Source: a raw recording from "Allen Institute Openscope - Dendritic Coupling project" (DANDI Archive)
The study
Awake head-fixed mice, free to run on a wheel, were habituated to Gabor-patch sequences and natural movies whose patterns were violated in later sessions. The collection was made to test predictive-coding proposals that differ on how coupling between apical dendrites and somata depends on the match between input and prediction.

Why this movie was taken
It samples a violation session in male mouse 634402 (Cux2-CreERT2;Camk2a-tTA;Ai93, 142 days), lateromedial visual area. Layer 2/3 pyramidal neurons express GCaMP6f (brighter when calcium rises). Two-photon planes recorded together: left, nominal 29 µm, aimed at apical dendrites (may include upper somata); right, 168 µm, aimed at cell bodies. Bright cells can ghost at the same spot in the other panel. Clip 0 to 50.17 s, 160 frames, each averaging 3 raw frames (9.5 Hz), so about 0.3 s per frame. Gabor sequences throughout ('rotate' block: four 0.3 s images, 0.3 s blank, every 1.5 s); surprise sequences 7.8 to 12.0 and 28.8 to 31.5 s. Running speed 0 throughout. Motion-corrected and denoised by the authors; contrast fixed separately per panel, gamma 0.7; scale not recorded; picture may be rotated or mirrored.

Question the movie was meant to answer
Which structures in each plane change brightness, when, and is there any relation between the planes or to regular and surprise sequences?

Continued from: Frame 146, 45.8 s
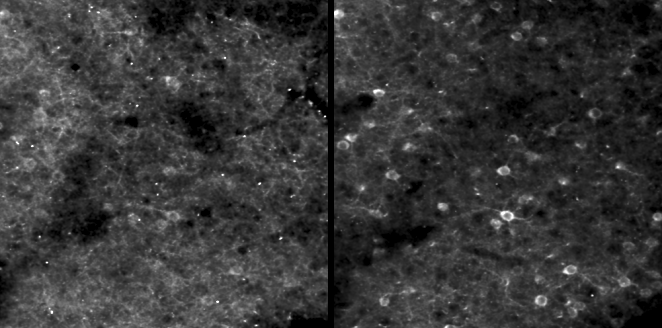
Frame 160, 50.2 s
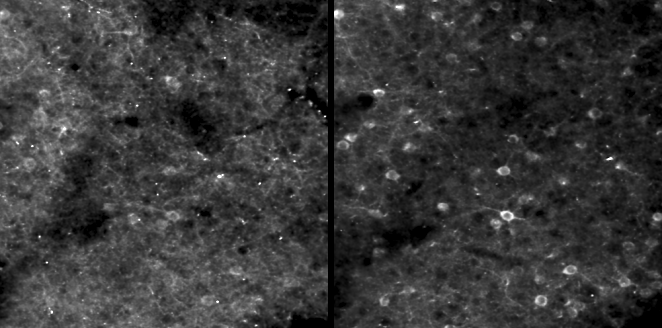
Calcium enters superficial dendrites twice more as regular sequences end the clip, the second time with their deep partners. Before that, the right-edge soma active at 12.3 s flares again at 46.7 s. At 48.0 s the deep soma in the upper-left corner flares, its fourth clear event after 5.7, 12.3 and 21.5 s, and is near rest by 48.9 s, fitting a short spike burst. A branched superficial process right of the central dark gap lights and fades with it. No deep soma flares beneath and it stayed dark at the corner cell's earlier flares, so it is probably dendritic calcium unrelated to that cell. Two superficial spots brighten at 48.6 s and fade by 49.5 s.

At 49.9 s the slanted deep profile and its two displaced superficial puncta light together, and all are brighter at 50.2 s. The left punctum and its small deep partner do the same. The soma near the pair stays at rest. These are the groupings seen at 31.9 to 32.2 s, with the same members, so repeated calcium entry into two dendrites crossing both depths is more likely than a depth shift. A top-edge deep cell flares at 50.2 s with a ghost. The clip ends before any decay. Like the earlier events, these show no consistent tie to surprise.

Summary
Layer 2/3 pyramidal neurons combine local and feedforward input near the soma with feedback arriving on apical tufts. Spikes, or local dendritic events, admit calcium, which GCaMP6f reports before clearance and unbinding dim it. In this stationary mouse, activity stayed sparse and passed between cells. Most somatic flares lasted under about a second, fitting short spike bursts; isolated spikes probably went unseen, since population imaging often detects under 10% of them (PMC8060029). The soma above and right of the brightest cell flared most often (1.3, 2.2, 8.2, 11.0, 23.0, 33.8, 35.0, 38.2, 42.6, 44.2 s). The upper-left corner soma flared at 5.7, 12.3, 21.5 and 48.0 s. Two lower-right somata differed: one flared at 6.3, 14.2, 29.7 and 43.2 s, its neighbour at 22.4 and 37.2 s. The brightest soma stayed steady. Small groups of superficial processes lit briefly, most widely at 43.2 s. Some lit repeatedly with small deep profiles displaced from them.

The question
Largely answered for the planes, only partly for surprise. Changes at the same spot in both planes are mostly probable ghosts. Displaced partners are not. A slanted deep profile and two superficial puncta lit together at 17.7, 32.2, 33.4, 38.2 and 50.2 s; a left punctum and a deep profile at 3.2, 6.3, 31.9 and 50.2 s; two left puncta and a deep profile at 7.9 and 21.5 s. Displaced nearby pairs with correlation above 0.75 numbered 18, against about 1 (at most 4) after shifting one plane in time. The deep partners are too small for somata, so they are probably apical dendrites rising at a slant. This supports coupling along apical dendrites; coupling between an identified soma and its tuft is not shown. The often-firing soma beside one punctum fired many times without it.

Neither surprise block evoked a shared response: active area in both planes stayed within the range of equally long stretches of the clip. A small upper-right soma fired strongly in the second block (30.6 s), but also at 2.5 and 24.3 s. Two blocks cannot exclude a surprise effect.

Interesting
1. The repeated cross-depth groups usually rose and fell together within the 0.3 s sampling. A back-propagating spike from an unidentified soma or a spike begun in the dendrite would both look like this. I am confident of the pairing, less of one cell owning both parts. A z-stack would trace the connection, and faster imaging would show which depth leads.

2. At 43.2 s scattered superficial dendrites flared and the whole mesh brightened slightly. The deep soma active then had flared three times before without lighting them. Shared feedback or arousal is plausible but unmeasured; pupil recordings and imaging of layer 1 axons would test it.

3. A few somata flared repeatedly while most neighbours stayed quiet. They may prefer particular Gabor images or be more excitable. Aligning their traces to each image across many trials would separate tuning from spontaneous firing. In primary visual cortex, violation responses evolved differently over days in somata and distal dendrites (PMC10860604), so one short clip is a weak test.

